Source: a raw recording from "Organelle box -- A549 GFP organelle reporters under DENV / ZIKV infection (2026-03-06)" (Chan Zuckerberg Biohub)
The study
Live human A549 lung adenocarcinoma cells, each well carrying one GFP-tagged organelle marker (MAP4, TOMM70, VPS35, ATG101, ATP1B3 or PEX3), are imaged on a spinning-disk confocal every 6 h, uninfected or after adding Dengue or Zika virus. The collection surveys organelles across these conditions; this field was not chosen for any particular event.

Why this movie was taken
It is one of 8 MAP4 fields from the Zika virus well, D1; 9 Dengue fields (C1) and 18 uninfected fields (A1, B1) share the marker and display settings. Left: GFP-MAP4, marking microtubules, as a maximum projection that may miss part of the cells' depth (gamma 0.7; the brightest parts can saturate). Right: label-free phase of the same field, one plane. Scale 0.353 µm per pixel. There are four frames, at 0, 6, 12 and 18 h after the first; filming began a few hours after virus was added, at an unstated dose. No channel shows which cells are infected. Cells may move, divide or detach unseen between frames. Bleaching, drift and focus are uncorrected. Fields of one well may overlap and are not independent replicates.

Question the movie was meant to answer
Do the microtubule network, cell shape or cell number change over 18 h in the Zika virus well, and does any change differ from that in uninfected wells?

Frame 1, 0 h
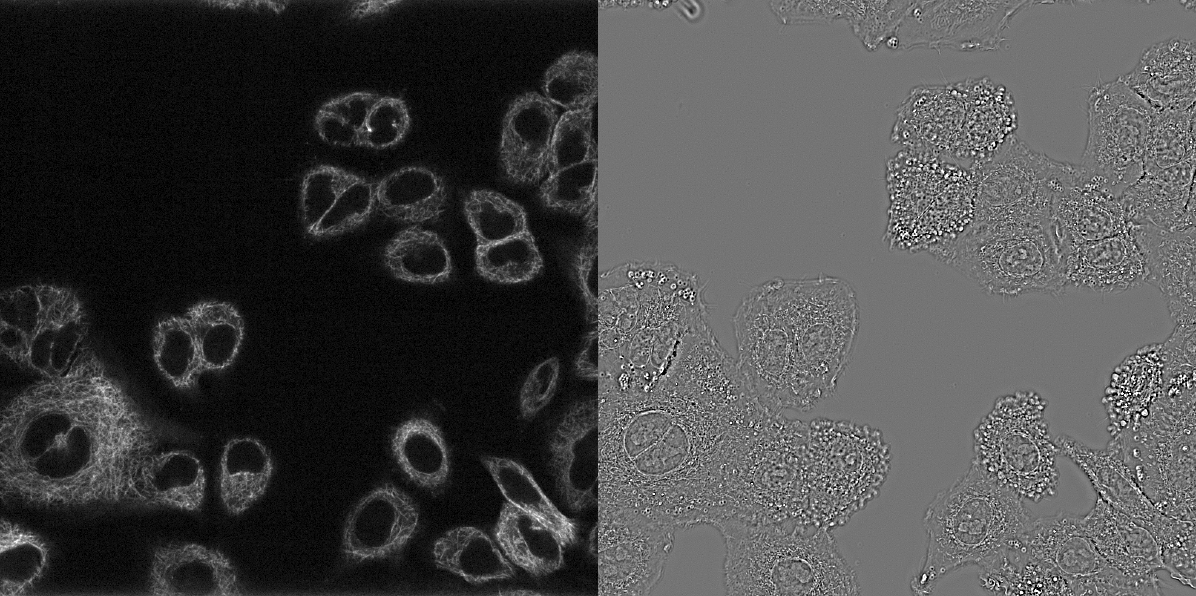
These A549 cells are flat epithelial tumour cells whose microtubules grow and shrink while shaping the cell, carrying organelles and, at division, building the spindle. MAP4 binds along the microtubule lattice and helps stabilise it, so GFP-MAP4 reports the decorated polymer. Zika replicates on ER membranes. In infected A549 cells studied elsewhere, most replication vesicles had gathered at the microtubule-organising centre on one side of the nucleus by 24 h, ringed by vimentin and enclosed with the nucleus in a microtubule cage (PMC13288479). The experiment asks whether the network, cell shape or cell number changes here beyond what uninfected wells show.

A few hours after virus addition, the cells are attached in loose islands with open substrate between them. Most are in interphase, with fine filaments woven around nuclei that exclude MAP4, and no clear spindle is visible. In phase, many cells spread well beyond their MAP4 signal, probably because their thin margins lie outside the projected depth. One very large cell has a dense, far-reaching array and a MAP4-positive cleft across its nuclear region, perhaps a deep nuclear fold or two apposed nuclei. Several nuclei are indented by microtubule-filled cytoplasm, and some cells are packed with granules or vesicles. Uninfected A549 cells show both, so neither identifies infection; this is the baseline.

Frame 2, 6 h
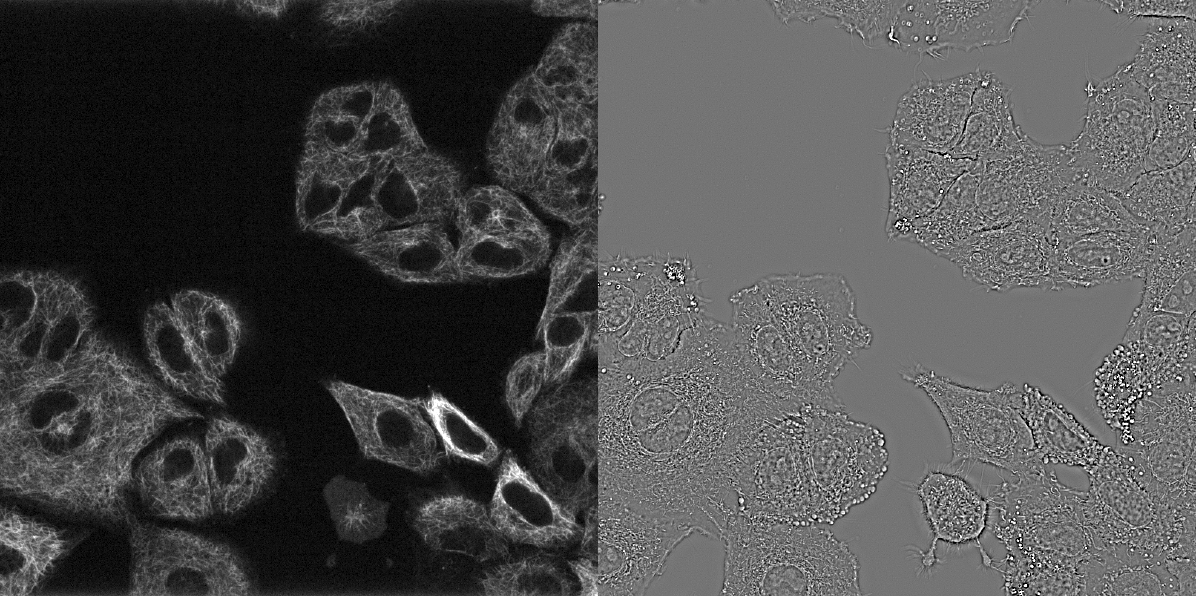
Most cells keep an intact interphase network, with no collapse or obvious cell loss. MAP4 filaments now reach much nearer the margins, although phase outlines of the left and upper islands have changed little. This supports the earlier idea that thin edges lay outside the projected depth, so a focus shift probably explains more of it than microtubule growth. The coarse granules of two upper-island cells have also faded, through flattening or focus.

The lower group has reorganised: angular cells extend into the gap, two with dense MAP4 bundles beside the nucleus, suggesting compaction or higher expression. Below them, a contracted cell tethered by retraction fibres has traded its network for diffuse MAP4 and a small aster, with no nuclear void. It is probably entering mitosis, when the interphase array dismantles and rebuilds as a spindle; retraction before death is possible. The large cell's nuclear cleft persists. Nothing here is specific to Zika.

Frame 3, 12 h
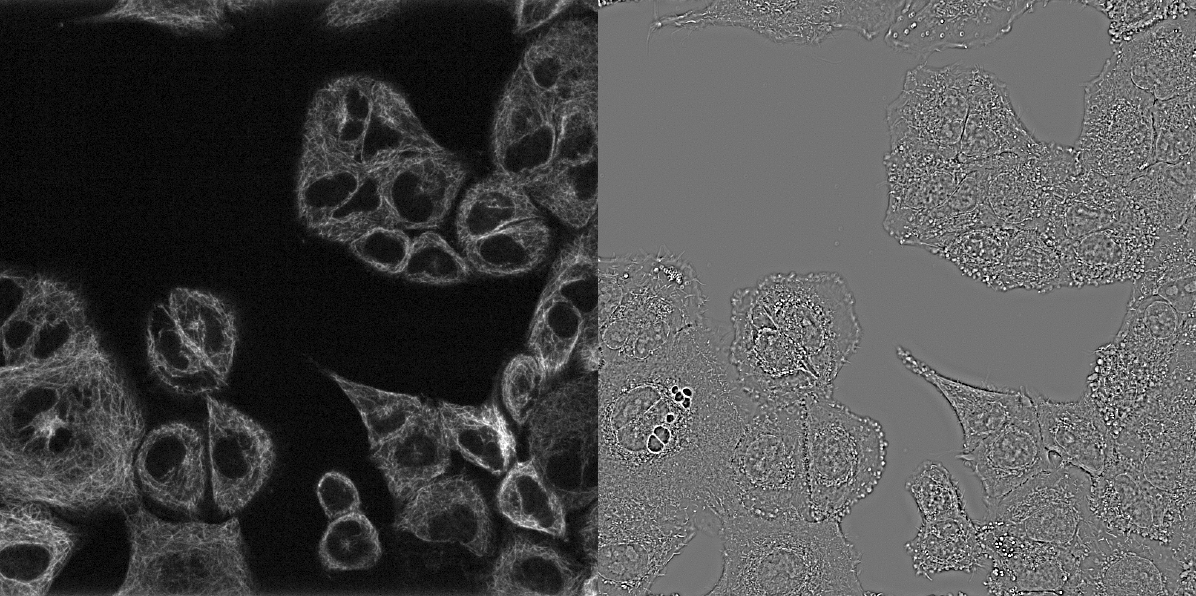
The population is still dividing, with no visible sign of network collapse. The contracted cell with the small aster has been replaced by two small touching cells, each with a nuclear void and a rebuilt rim of MAP4-decorated microtubules. This favours mitosis over the retraction-before-death alternative. Two more pairs of nucleated cells now occupy the places of single cells, one at the lower edge of the upper island and one in the angular group. Those are probably divisions too, although a neighbour could have moved in unseen.

The leading angular cell has drawn out a thin process into the gap. The brightest compact cell beside it has spread and its MAP4 bundles have loosened, so compaction probably contributed to its earlier brightness.

The large cell has acquired a cluster of clear vacuoles beside its nucleus, with small gaps in the MAP4 array alongside, while its long-range array persists. Zika can swell the ER into vacuoles (PMC6971992), but macropinosomes or swollen endolysosomes would look similar. Comparable clusters are not apparent in two other fields of this well or in three uninfected fields, so this is one cell's event and weak evidence of infection.

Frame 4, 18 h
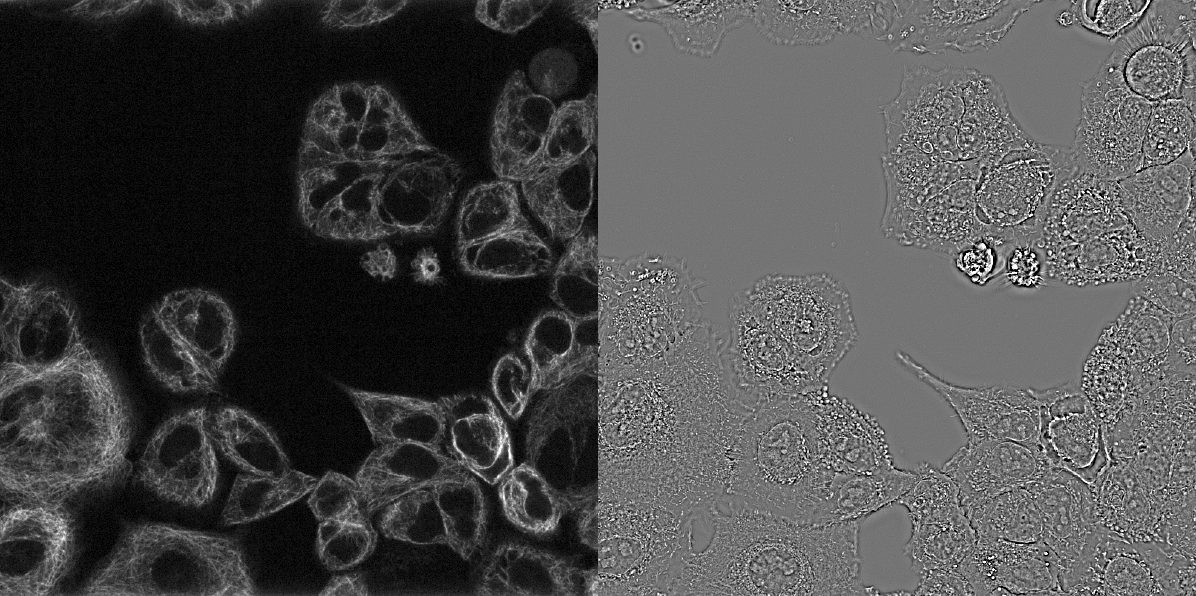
Division and death now run side by side, while most cells keep a MAP4-decorated network. The two small cells at the lower edge of the upper island, probably sisters, have shrunk into separate granular, blebbed bodies with clumped MAP4. This is probably apoptosis, in which the cytoskeleton contracts and is dismantled. Zika, a faulty division or ordinary turnover could cause it; wild-type A549 cells given a low dose elsewhere kept their confluency for six days (PMC7349056), but the dose here is unknown.

In the central pair, an elongated and a triangular cell replace the right-hand cell, and two nucleated cells replace one at the base of the angular group, so both probably divided. The earlier post-mitotic pair has joined its neighbours. At the upper right, a cell has rounded up on retraction fibres with diffuse MAP4, probably for mitosis, although no spindle is resolved; an uninfected cell rounds similarly around a clear spindle.

One cell in the upper island and one in the angular group have become sharply bounded in phase, with MAP4 in a rim around a large round void. Similar cells are common at this hour in two other fields of this well and not apparent in three uninfected fields, so infection could contribute, but contraction or one cell inside another would also fit.

The large cell's clear vacuoles are no longer visible in phase. A microtubule-poor zone lies on that side of the nucleus behind a denser MAP4 arc, so they may have resolved or left the phase plane.

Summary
Microtubules shape A549 cells, carry organelles and build the spindle; MAP4 binds and helps stabilise them, so GFP-MAP4 reports the decorated polymer. At 0 h, loose islands of mostly interphase cells had filaments woven around their nuclei. By 6 h, MAP4 reached nearer the margins although several phase outlines barely changed, so focus probably contributed. The lower group had become angular, and a contracted cell held diffuse MAP4 and a small aster. By 12 h, two small nucleated cells with rebuilt networks occupied its place, supporting mitosis; two other cells had probably divided, and the giant cell held clear vacuoles. By 18 h, the new pair had joined its neighbours, two further cells had probably divided, and an upper-right cell had rounded, probably for mitosis. Two likely sisters had become blebbed bodies with clumped MAP4, probably apoptotic, and two other cells had become sharply bounded, with MAP4 rimming large round voids. The vacuoles were no longer visible. Most cells kept a network while the population turned over.

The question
The movie, set beside two other Zika fields and three uninfected ones, answers this partly. The network is dismantled and rebuilt around probable divisions and lost in two probably dying cells, with no general collapse. Its 0–6 h expansion toward the margins also occurs in two of the three uninfected fields, so it is not specific to Zika and may reflect focus. Cell number is modestly affected by about five probable divisions and two probable deaths, but cells crossing the field edges prevent a firm net count; uninfected cells also round and divide. Cell-covered area rises here from about 57% to 68%. From 12 to 18 h it gains 1–3 percentage points in the three Zika fields and 6–12 in the uninfected ones, which began at equal or lower cover. Over the same interval, coarse phase boundaries of rounded, dying or sharply bounded cells rise in all three Zika fields (here from 1.1% to 2.8% of cell area) and fall in the two uninfected fields that stay in focus. This suggests a late difference in cell shape and spreading, but it compares one Zika well with two uninfected wells, fields may overlap, density and focus differ, and no marker shows infection, so Zika is not established as the cause.

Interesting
1. The probable sisters at the upper island's lower edge die within the same interval (12–18 h). They may share inherited damage, a faulty division or infection of their mother. Kinship is moderately likely, cause unknown. Test with minute-scale lineage imaging, a caspase reporter and viral staining, against uninfected sister pairs.

2. The sharply bounded cells with MAP4-rimmed voids at 18 h recur in the two other Zika fields and are not apparent in the three uninfected fields at that hour. They could be cells contracting among their neighbours, giant vacuoles, or cell-in-cell structures (entosis), which mitotic rounding can drive and ROCK inhibition suppresses in other epithelial cells (PMC5505699). Confidence is moderate for the well-level difference, low for its identity or a viral cause. Test with z-stacks, membrane, DNA and viral stains, and ROCK inhibition, in replicate wells.

3. The giant cell keeps a dense array and MAP4 inside its nuclear outline, cleft-like at first and star-like at 12 h. An uninfected field holds a large cell with a similar divided nuclear outline and internal MAP4, so infection is not needed to explain it. It may be polyploid or binucleate, with microtubules between or over nuclear lobes. Confidence is moderate for abnormal nuclear architecture, low for ploidy. Test with DNA, lamin and centrosome labelling in z-stacks.

